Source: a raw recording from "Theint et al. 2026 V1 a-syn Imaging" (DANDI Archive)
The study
Lewy body dementias involve alpha-synuclein aggregates in cortical neurons and impaired visual perception. The authors inject primary visual cortex (V1) of Thy1-jRGECO1a mice with alpha-synuclein pre-formed fibrils, which seed aggregates, or a control solution, and image the awake mice through a cranial window over the following months.

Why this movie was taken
It is one of many recordings made to compare spontaneous and visually evoked activity. Mouse 598, awake and head-fixed, is filmed in upper layers of V1 5 months after injection; the file does not say which injection it got. jRGECO1a brightens when neurons and their processes fire; it does not report aggregates. Left: fluorescence. Right: rise above each pixel's 30th percentile in the clip, black 0% to white +60%; faint flickering grain is photon noise. By protocol, gratings in one of 8 directions appear for 1 s with 3 s of gray between; onset times and directions are not in the file. The clip covers 59.6 s of a longer recording, taken at 10 Hz with 4 raw frames averaged (0.4 s per frame), 1.1 µm per pixel. Frames are rigidly aligned; motion in depth remains, and bleaching is uncorrected.

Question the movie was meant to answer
How, if at all, does activity in this field vary in time and place while gratings are shown?

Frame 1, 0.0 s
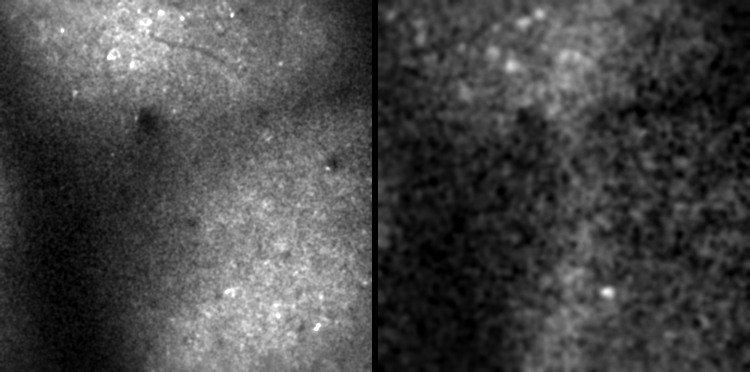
The system is upper-layer V1 in an awake mouse, where Thy1-driven jRGECO1a fills excitatory neurons and their processes. Spikes open voltage-gated calcium channels, and calcium binding brightens the indicator within tens of milliseconds; in Thy1-jRGECO1a lines the signal then halves in roughly 0.1–0.2 s [PMC6181368], so a cell that stops firing should be nearly dark one 0.4 s frame later. Several somata appear as rings because the indicator is largely kept out of the nucleus, while the haze between them is neuropil, the pooled dendrites and axons. The broad dark bands are probably shadows of large surface vessels, the small dark holes probably vessels diving into cortex, and the thin dark curve a capillary. These split the usable cortex into an upper patch and a lower one.

Mouse V1 neurons are often direction- or orientation-tuned, without an orderly orientation map, so gratings should recruit scattered cells over shared neuropil activity. The clip tests whether that happens here; it cannot show aggregates or which injection was given.

At the start a few soma-sized spots are active in the upper patch and one soma in the lower patch stands out alone. Neuropil looks diffusely raised, but most of that is the not-yet-bleached indicator compared with a baseline from the whole clip, so it says little about activity. Whether a grating is on is unknown.

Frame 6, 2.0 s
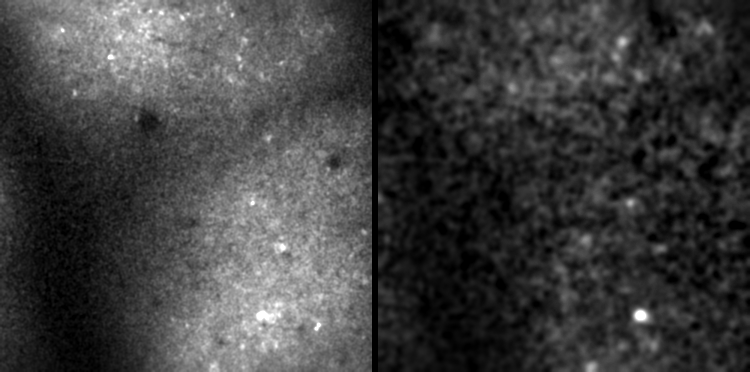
Activity moves from diffuse neuropil signal to a few scattered cells. The soma that stood out earlier dims by 0.4 s and is almost gone by 0.8 s, as expected when spiking stops and calcium is pumped out. The lower patch then stays quiet until, between 1.2 and 1.6 s, one soma jumps beyond the +60% ceiling and a second, further up the patch, brightens with it. The first is still at the ceiling at 2.0 s, so it probably fired a burst or kept firing; the second has nearly faded, implying a briefer discharge, while a weaker spot appears elsewhere.

Near-simultaneous recruitment of separated cells would fit a grating driving similarly tuned neurons, but spontaneous firing fits equally well: most neighbours stay silent, and the neuropil falls, most clearly in the upper patch. The capillary and some rings there also lose definition by 2.0 s, so depth motion may explain the small spots appearing there, though less easily the strong, isolated soma response.

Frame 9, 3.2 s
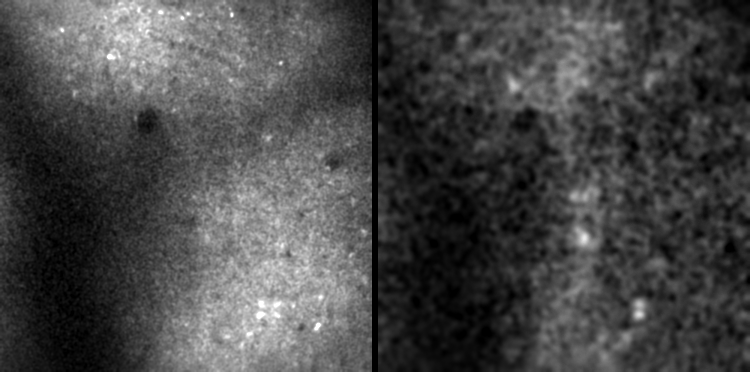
The lower-patch neurons quiet almost together, then two of them fire again under a broader neuropil rise. The strong basal soma stays at the ceiling at 2.4 s, while its partner from 1.6 s, about 100 µm away, stays dark. The weaker spot from 2.0 s persists, another lower-patch cell about 60 µm from it joins, and an upper-patch soma brightens too. By 2.8 s the lower spots are nearly gone and the basal soma has dropped, though it keeps more signal than this fast indicator should leave after silence, so it is probably still firing a little. Their joint fall suggests a shared drive ending, perhaps a grating, but does not prove it.

At 3.2 s neuropil rises in both patches, as widespread synaptic input could produce. The basal soma brightens again, and the hotspot near the lower patch's vessel-side edge lies where the second 1.6 s soma was, so it is probably that cell, slightly out of focus or with its dendrites. Beside the basal soma a second spot appears about 12 µm away, probably a neighbouring cell; other bright spots are not doubled, so sideways blur explains it poorly. The strip of raised neuropil follows the vessel shadow, but the tissue stays about as sharp, so depth motion is probably a small part.

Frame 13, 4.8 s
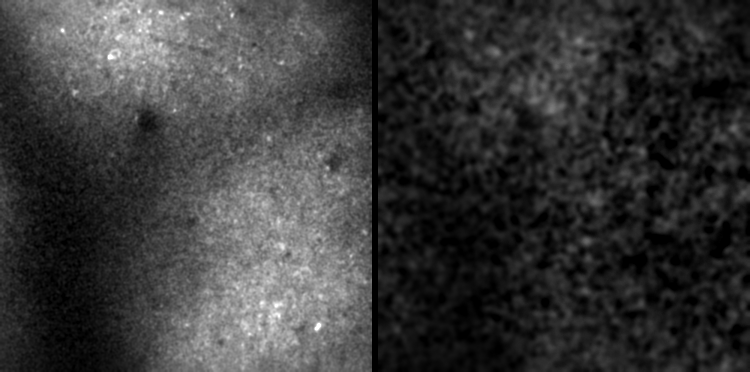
The network recruits a wider scattered set of neurons, then quiets almost everywhere. At 3.6 s several soma-sized responses peak together in both patches, over still-raised upper neuropil, and the basal soma is back at the ceiling. They then part ways: the hotspot at the vessel-side edge lasts through 4.4 s, while the spot just above it disappears by 4.0 s. In the 12 µm pair, the basal soma goes dark by 4.0 s while its neighbour stays bright and fades through 4.4 s, which supports two separate cells. In the upper patch a ring-shaped soma brightens at 3.6 s, dims, brightens again at 4.4 s, then fades, probably two short discharges.

By 4.8 s only faint neuropil signal remains near the diving vessel. Losses within a single frame are what this fast indicator shows when firing stops, and the tissue's sharpness barely changes, so depth shifts are not needed to explain them.

This wave begins about 2 s after the previous one, shorter than the 4 s grating cycle, so both cannot be onset responses to successive gratings; spontaneous, offset or movement-related activity could explain either.

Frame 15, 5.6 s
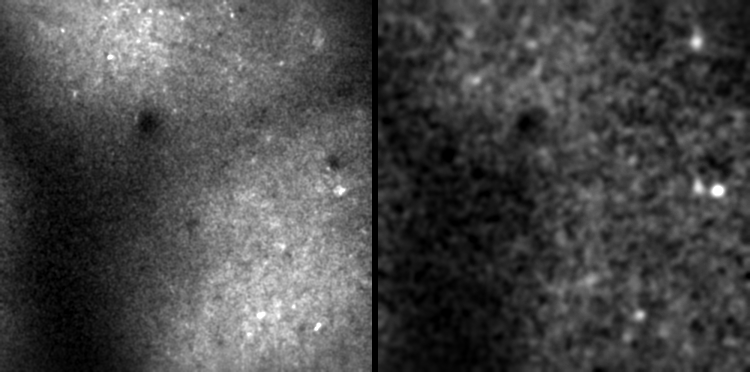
Out of a quiet field, V1 recruits a sparse set of neurons and a strong shared neuropil rise within one frame. Activity stays low through 5.2 s, when two somata, one in each patch, may already be rising faintly. By 5.6 s the one just below the lower patch's small diving vessel is past the +60% ceiling, probably from a burst, and a close neighbour responds slightly less. The upper-patch soma is also bright, so these cells may share an input despite their separation. The basal neuron that fired at 1.6–3.6 s lights again, more weakly.

Neuropil climbs about 10% in both patches between 5.2 and 5.6 s. In mouse V1, neuropil fluctuations are coherent over at least 200 µm [PMC5519560], so widespread synaptic drive fits such a joint rise. The image softens only slightly, which explains neither the haze nor the compact responses well.

This onset follows the 1.2–1.6 s recruitment by about 4 s, matching the grating cycle. One interval could be coincidence; another sparse onset near 9.2–9.6 s would strengthen the case.

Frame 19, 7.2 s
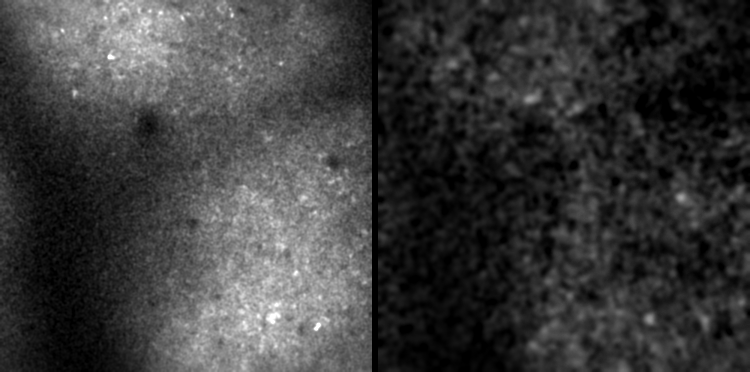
V1 carries its shared drive to a peak, widens the response, then falls nearly silent. At 6.0 s neuropil in both patches is about 15% above its 5.2 s level, while a third cell brightens just below the active pair and a strong, elongated signal appears near the lower patch's base, perhaps two adjoining somata or a soma with its dendrite. Tissue landmarks stay about as sharp and bright, so this rise is probably neural rather than a focus shift. The late cells fade within a frame or two, implying brief discharges. The strong soma stays at the ceiling through 6.4 s, after its neighbour and the upper-patch soma have dimmed, so it probably fired longest; by 6.8 s its calcium is mostly cleared. A few spots, one of them bright, flicker in the upper patch at 6.4–6.8 s, but by 7.2 s little remains beyond weak ones.

This strong response starts about 4 s after the 1.6 s one, which modestly favours gratings. But a different cell leads it, the earlier leader fired again to 3.6 s, and the broad rise at 3.2 s has no counterpart at 7.2 s, so the repeat is incomplete.

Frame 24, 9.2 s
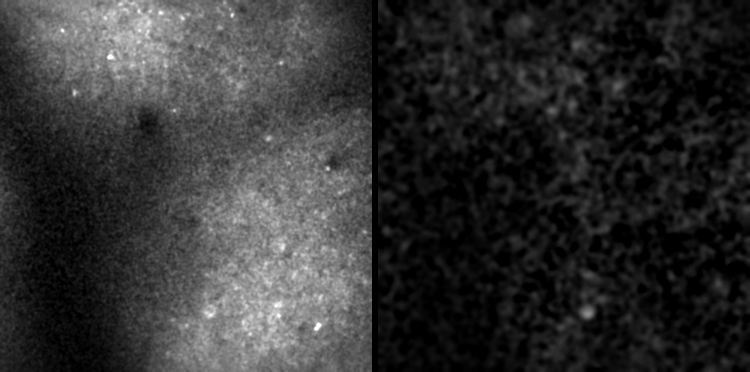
V1 fires in isolated cells at staggered times while most of the field stays quiet. One soma near the upper patch's outer edge jumps past the +60% ceiling at 7.6 s, holds there at 8.0 s and drops by 8.4 s, probably a burst. As it fades, two adjoining spots in the same patch, probably neighbouring somata about 15 µm apart, rise together from 8.0 to 8.4 s. In the lower patch another soma reaches the ceiling within one frame at 8.4 s, and a weaker cell about 65 µm away lights with it.

By 8.8 s these signals have fallen steeply. The strong lower soma keeps a dim ring through 9.2 s; the indicator should have cleared by then, so a few further spikes are likelier than slow decay. Neuropil rises little throughout, so broad synaptic drive was probably weak, and depth motion poorly explains such compact, separate responses.

These onsets come 2–3 s after the 5.6 s recruitment, in the gray period if that marked a grating, which favours spontaneous firing. No new recruitment is visible at 9.2 s; 9.6 s remains the test.

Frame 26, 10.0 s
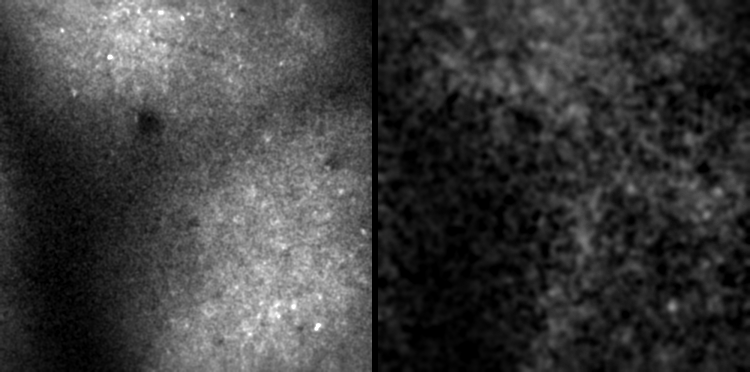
V1 fails the 9.6 s test: the last active soma in the lower patch loses its remaining signal by then, as expected once its last few spikes end, and no cell fires strongly in its place. Only faint neuropil signal remains, mainly in the upper patch. This weakens the case for gratings starting near 1.6, 5.6 and 9.6 s but does not exclude it, because a grating in another direction could drive cells outside this plane or field.

At 10.0 s neuropil rises across the upper patch, by about 6%, and along the lower patch's vessel-side edge, with weak soma-sized spots below the small diving vessel and one near the lower base. Broad synaptic input, from a late grating response or a change in arousal, could raise dendrites and axons while driving few somata to burst. The rise repeats the 3.2 s layout along the vessel shadow, but the tissue is as sharp as in the frame before, so depth motion is probably not its main cause. With no strong soma response, one frame cannot say what drives it.

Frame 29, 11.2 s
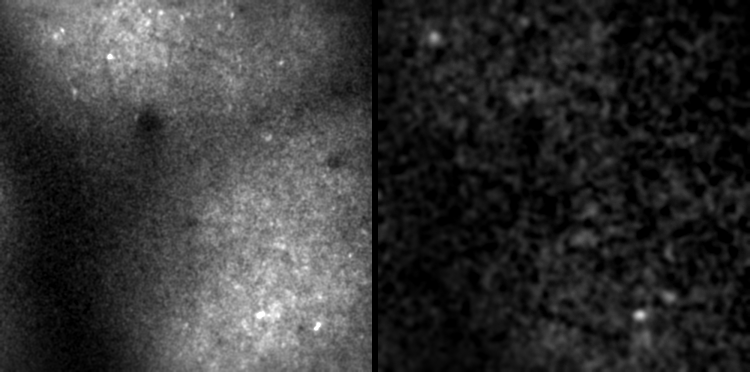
V1 turns the 10.0 s neuropil rise into a brief, sparse burst of firing, then quiets. At 10.4 s three compact signals appear in the lower patch: two somata about 27 µm apart on the near side of its small diving vessel, and a strong soma near its base. Neuropil in the lower patch peaks with them. Broad input followed by recruited cells also occurred at 3.2–3.6 s, so the 10.0 s rise was probably neural.

The two upper members are nearly gone by 10.8 s, implying a short discharge, while the basal soma dims. By 11.2 s a spot about 11 µm beside it is bright. It sits exactly where the basal neuron fired at 1.6–3.6 and 5.6 s, so this is that cell returning, not a sideways shift of its neighbour. One upper-patch soma near its outer edge also brightens as neuropil falls in both patches.

The 10.4 s onset is 0.8 s later than the 1.6 and 5.6 s onsets predicted, though it comes 4 s after the field was busy at 6.4 s. The staggered later responses also fit spontaneous firing.

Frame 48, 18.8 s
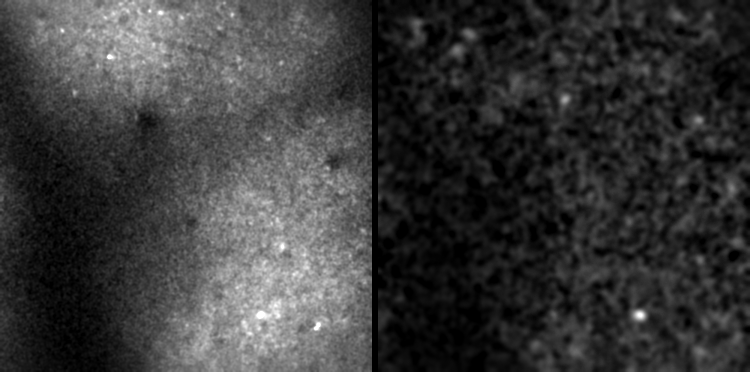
V1 settles into a lull of weak, scattered firing, then recruits one of its widest sets of separate lower-patch neurons so far. The basal neuron stays bright at 11.6 s and fades by 12.4 s, when only one weak soma near the field's edge is lit. A few upper-patch somata brighten at 12.8–13.2 s; almost nothing is lit at 13.6 s. Six modest spots then scatter across both patches around 14.4 s, one upper-patch soma follows at 14.8 s, and the basal neuron fires alone for one frame at 16.0 s.

By 17.6 s six compact, soma-sized signals are up across the lower patch, just before neuropil peaks at 18.0 s, suggesting shared drive to scattered cells. They include the basal neuron and two cells that also fired at 3.6 and 5.6 s. All have faded by 18.0–18.4 s; at 18.8 s the basal neuron reaches the ceiling again, so this is renewed firing, with weaker spots in the upper patch. Its fixed position and the compact signals make depth motion a poor explanation.

The 10.4 and 14.4 s sets follow activity at 6.4 s by one and two grating cycles, but the 3.6, 8.4 and 17.6 s sets do not fit that spacing, so spontaneous firing explains the mixture equally well.

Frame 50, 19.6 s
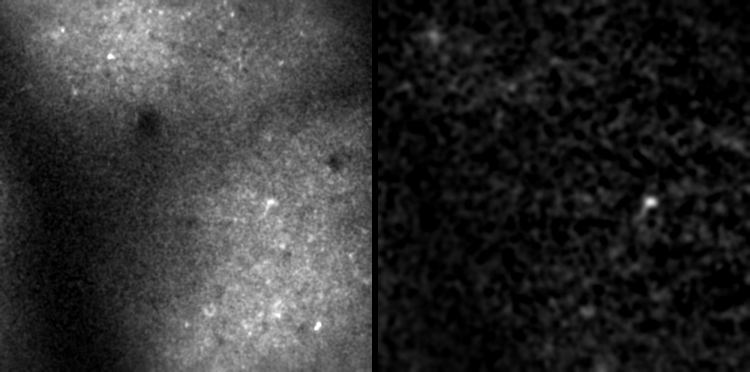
V1 falls back to sparse firing: neuropil dims across both patches and activity passes from the basal neuron to a single other cell. The basal neuron loses nearly all its signal between 18.8 and 19.2 s. In Thy1-jRGECO1a lines the signal halves in roughly 0.1–0.2 s [PMC6181368], so one 0.4 s frame is enough to clear it once spiking stops; the same cell fell as steeply after 3.6 s. Its 18.8 s response was therefore a short burst.

At 19.6 s a compact soma in the middle of the lower patch brightens strongly with a thin process attached, probably a dendrite. Calcium raised in both would fit a burst whose spikes spread back into the dendrite, though a process newly in focus could add to it. The cell gave a weak signal at 14.0 s, so it was already within the plane.

This response comes 2 s after the 17.6 s recruitment, off a 4 s spacing, and involves one cell, so it tells little about gratings.

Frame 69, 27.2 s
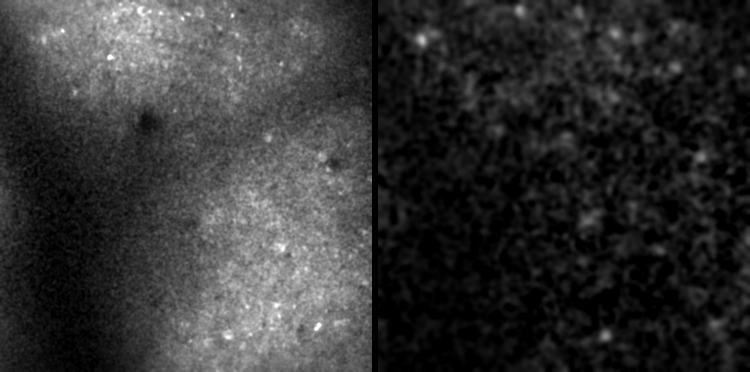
V1 concentrates its strongest firing in one lower-patch neuron for about 3 s, adds a few cells around it, falls quiet, then spreads weaker activity across more cells. The 19.6 s soma fades through 20.0 s. At 20.8 s the basal neuron begins to rise under a broad haze; tissue landmarks dim then and the haze reaches into the vessel shadow, so defocus may add to it. The neuron is at the ceiling from 21.2 to 22.4 s, dips at 22.8–23.2 s, returns to the ceiling at 23.6 s and is gone by 24.4 s. So long a run in so fast an indicator means repeated bursts, outlasting any 1 s grating.

At 22.4–22.8 s other somata join, most strongly in the upper patch and including one at its top edge. Landmarks lose about a quarter of their contrast at 22.8–23.2 s, so the tissue moved; this may expose some of these cells and cause part of the basal neuron's dip.

After near silence at 25.2–25.6 s, scattered cells in both patches light at 26.4–26.8 s as neuropil climbs, and several upper-patch spots follow at 27.2 s. The 22.4–22.8 and 26.4–26.8 s sets are 4 s apart and extend the 6.4, 10.4 and 14.4 s spacing, although 18.4 s was quiet. That weakly favours a grating contribution; spontaneous firing still fits.

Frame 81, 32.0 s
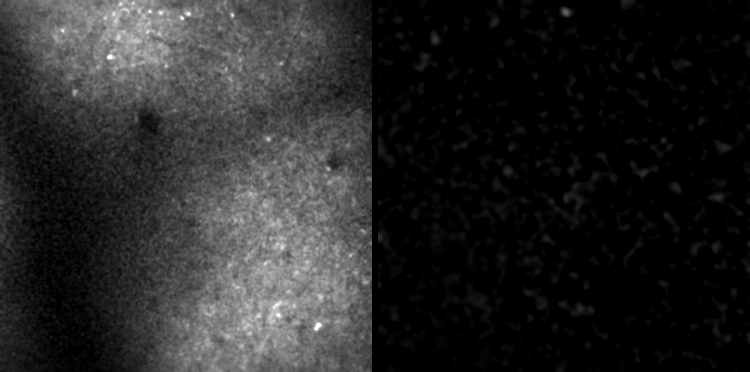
V1 shifts its activity from the upper patch to the lower one, then winds down to near silence. By 28.0 s most upper-patch spots have weakened while neuropil rises across the lower patch, strongest toward its base and away from the vessel shadow, with several soma-sized signals there. Shared synaptic drive to dendrites and a few somata would fit, and the tissue stays about as sharp.

This drive is brief: at 28.4 s only a few spots remain, two of them near the top of the upper patch, and by 28.8 s the signals have largely cleared. At 29.6 s two basal somata are modestly active, one of them the repeatedly firing basal neuron and the other at the site of the elongated 6.0 s signal, which peaks at 30.0 s; both are dim by 30.4 s. One soma at the top edge of the upper patch, already lit at 28.4 s, outlasts them: it is visible at 30.4 s, brightest at 31.2–31.6 s and faint at 32.0 s, probably from its own sparse firing.

The broad 28.0 s rise and the two-cell response at 29.6 s continue no 4 s spacing convincingly, and nothing wide follows at 30.4 s, so spontaneous fluctuation explains this stretch at least as well.

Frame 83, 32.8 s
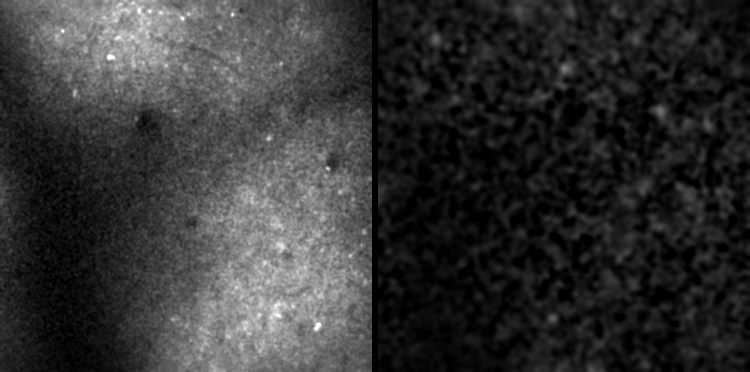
V1 leaves near silence with a field-wide neuropil rise rather than a burst of firing. The soma at the upper patch's top edge has lost its remaining signal by 32.4 s, as expected once it stops spiking, while both patches lift. By 32.8 s neuropil is about 8–9% above its 32.0 s level, comparable to many earlier rises; it only looks faint because bleaching has carried the field below its whole-clip baseline. A few weak soma-sized spots accompany it: one in the upper patch, one near the shadow between the patches and one near the lower base. None approaches the +60% ceiling, so any somatic firing is probably slight.

Shared synaptic input to dendrites and axons could cause this, perhaps with a change in arousal. The lift also reaches the vessel shadow, but that shadow still passes dimmed light from the same tissue, so this does not mark it as an artefact. The tissue stays as sharp as before, which argues against a large depth shift.

The rise brings no wide set of cells, so it gives little support to a grating response.

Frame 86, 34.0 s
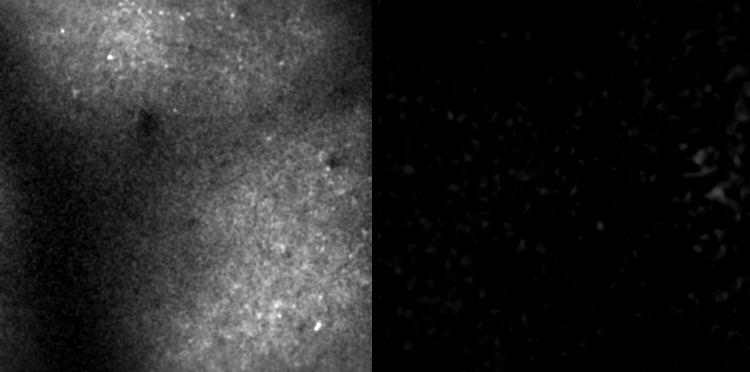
V1 drops back to near silence rather than building the neuropil lift into a burst. The lift persists at 33.2 s with a few weak soma-sized spots, then falls by about 10% across both patches by 34.0 s. The vessel shadow darkens with the neuropil, as expected for light that comes from the same tissue. Small unresponsive bright landmarks keep their contrast, so a drop in overall brightness explains the fall poorly; the end of shared synaptic drive, with calcium cleared within a frame or two, fits better.

The main local exception is a probable soma beside the lower patch's small diving vessel. It brightens at 33.2 s, and weak signal remains there and just below through 34.0 s, well under the ceiling, so a few spikes are possible. The residue partly curves around the vessel, however, so tissue movement or a change in vessel width could also produce it.

No scattered ensemble appears at 33.6 s, although a grating that drives few cells here cannot be excluded.

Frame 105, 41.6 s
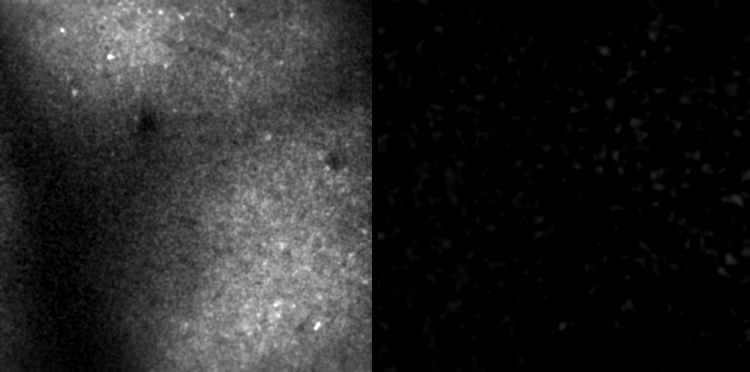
V1 stays mostly quiet, with shifting neuropil signal and one strong burst from a neuron at the upper patch's top edge. A soma near the lower base is lit at 34.4–34.8 s. From 34.8 s the top-edge neuron brightens, and at 35.6–36.0 s it is at the ceiling as a clear cytoplasmic ring, while neuropil rises about 10% in the upper patch and less in the lower one. Two other upper-patch cells light modestly with it. By 36.4 s its signal is fading, with one more soma lit beside the lower patch's small diving vessel. So local drive, centred on the upper patch, probably fed this burst.

At 37.6 s the basal neuron gives a brief, elongated response, perhaps the soma with a process. The top-edge neuron recovers at 39.2 s with a weaker companion nearby, after most neuropil signal has cleared; this local recovery fits renewed spiking. A faint lift at 40.4 s has few distinct somata and is nearly gone by 41.6 s.

Only a few cells are active at a time here, and they do not form sets at 4 s intervals, so staggered spontaneous firing fits better, though weakly driving gratings remain possible.

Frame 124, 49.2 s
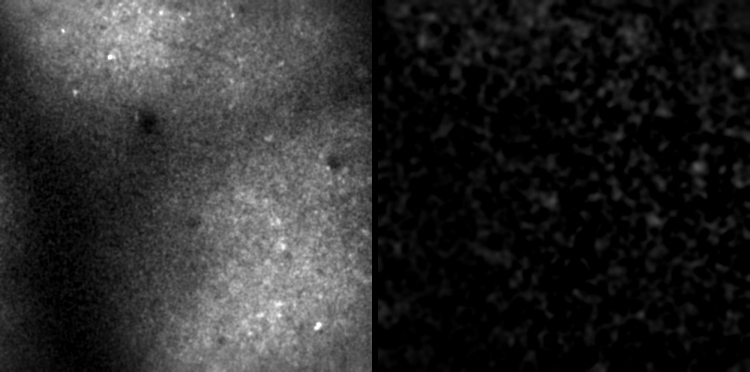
V1 breaks a quiet stretch with strong firing that passes from the upper patch to the lower one. A neuropil rise of about 8–10% at 42.4–42.8 s carries only a few modest spots and is nearly gone by 44.0 s, so shared drive can leave somata almost silent. At 44.8–45.2 s one soma at the very edge of the field is bright, and 45.6 s is dark again.

From 46.4 s one upper-patch soma is near the +60% ceiling, and at 46.8 s the top-edge neuron joins it, again with a clear cytoplasmic ring; both probably burst. By 48.0 s both are dark and the basal neuron is at the ceiling, about 12 µm from a weaker spot lit at 46.8 s, the same neighbour that fired beside it at 3.2–4.4 s. Fixed landmarks support two cells firing in turn. Two other lower-patch spots and a scattered few elsewhere join, as neuropil peaks at 48.0–48.4 s, but by 49.2 s only faint neuropil signal remains.

The upper responses began after 45.6 s, so a grating near then remains possible. The later basal firing suits spontaneous activity better, though delayed or offset responses cannot be excluded.

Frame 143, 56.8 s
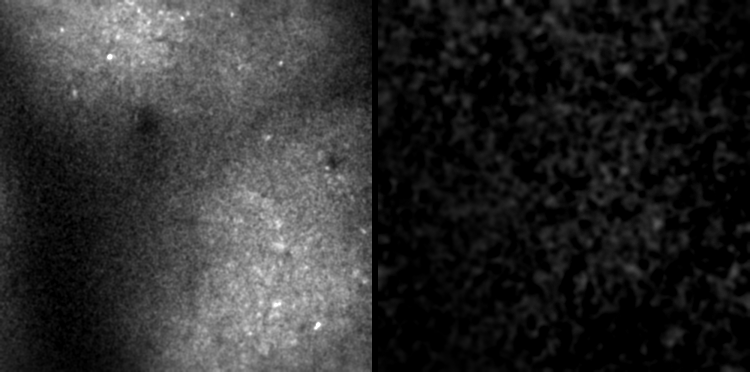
V1 fires its basal neuron once more, then recruits one last scattered set of cells and quiets. At 49.6 s the basal neuron is back at the ceiling, and it is dark by 50.4 s, a short burst much like the 48.0 s one. At 50.4 s two adjacent soma-sized spots near the top of the upper patch are modestly active. At 51.6 s an upper-patch ring-shaped soma lights up with three separate lower-patch somata, the strongest being the basal neuron, over slightly raised basal neuropil. A shared input could drive such separated cells. The image softens from 51.2 to 52.0 s, so tissue movement may shape part of this, but the set is compact and lasts one frame while the softening lasts three. All are dark by 52.8 s, implying brief discharges.

At 54.0–54.4 s only weak neuropil signal returns, mainly low in the lower patch and without strong somata, and it clears by 55.6 s. At 56.8 s neuropil rises again, broadly and across the vessel shadow, which carries dimmed light from the same tissue; shared synaptic drive is plausible, with some added softening.

The 49.6 and 51.6 s events are 2 s apart, so both cannot follow successive grating onsets.

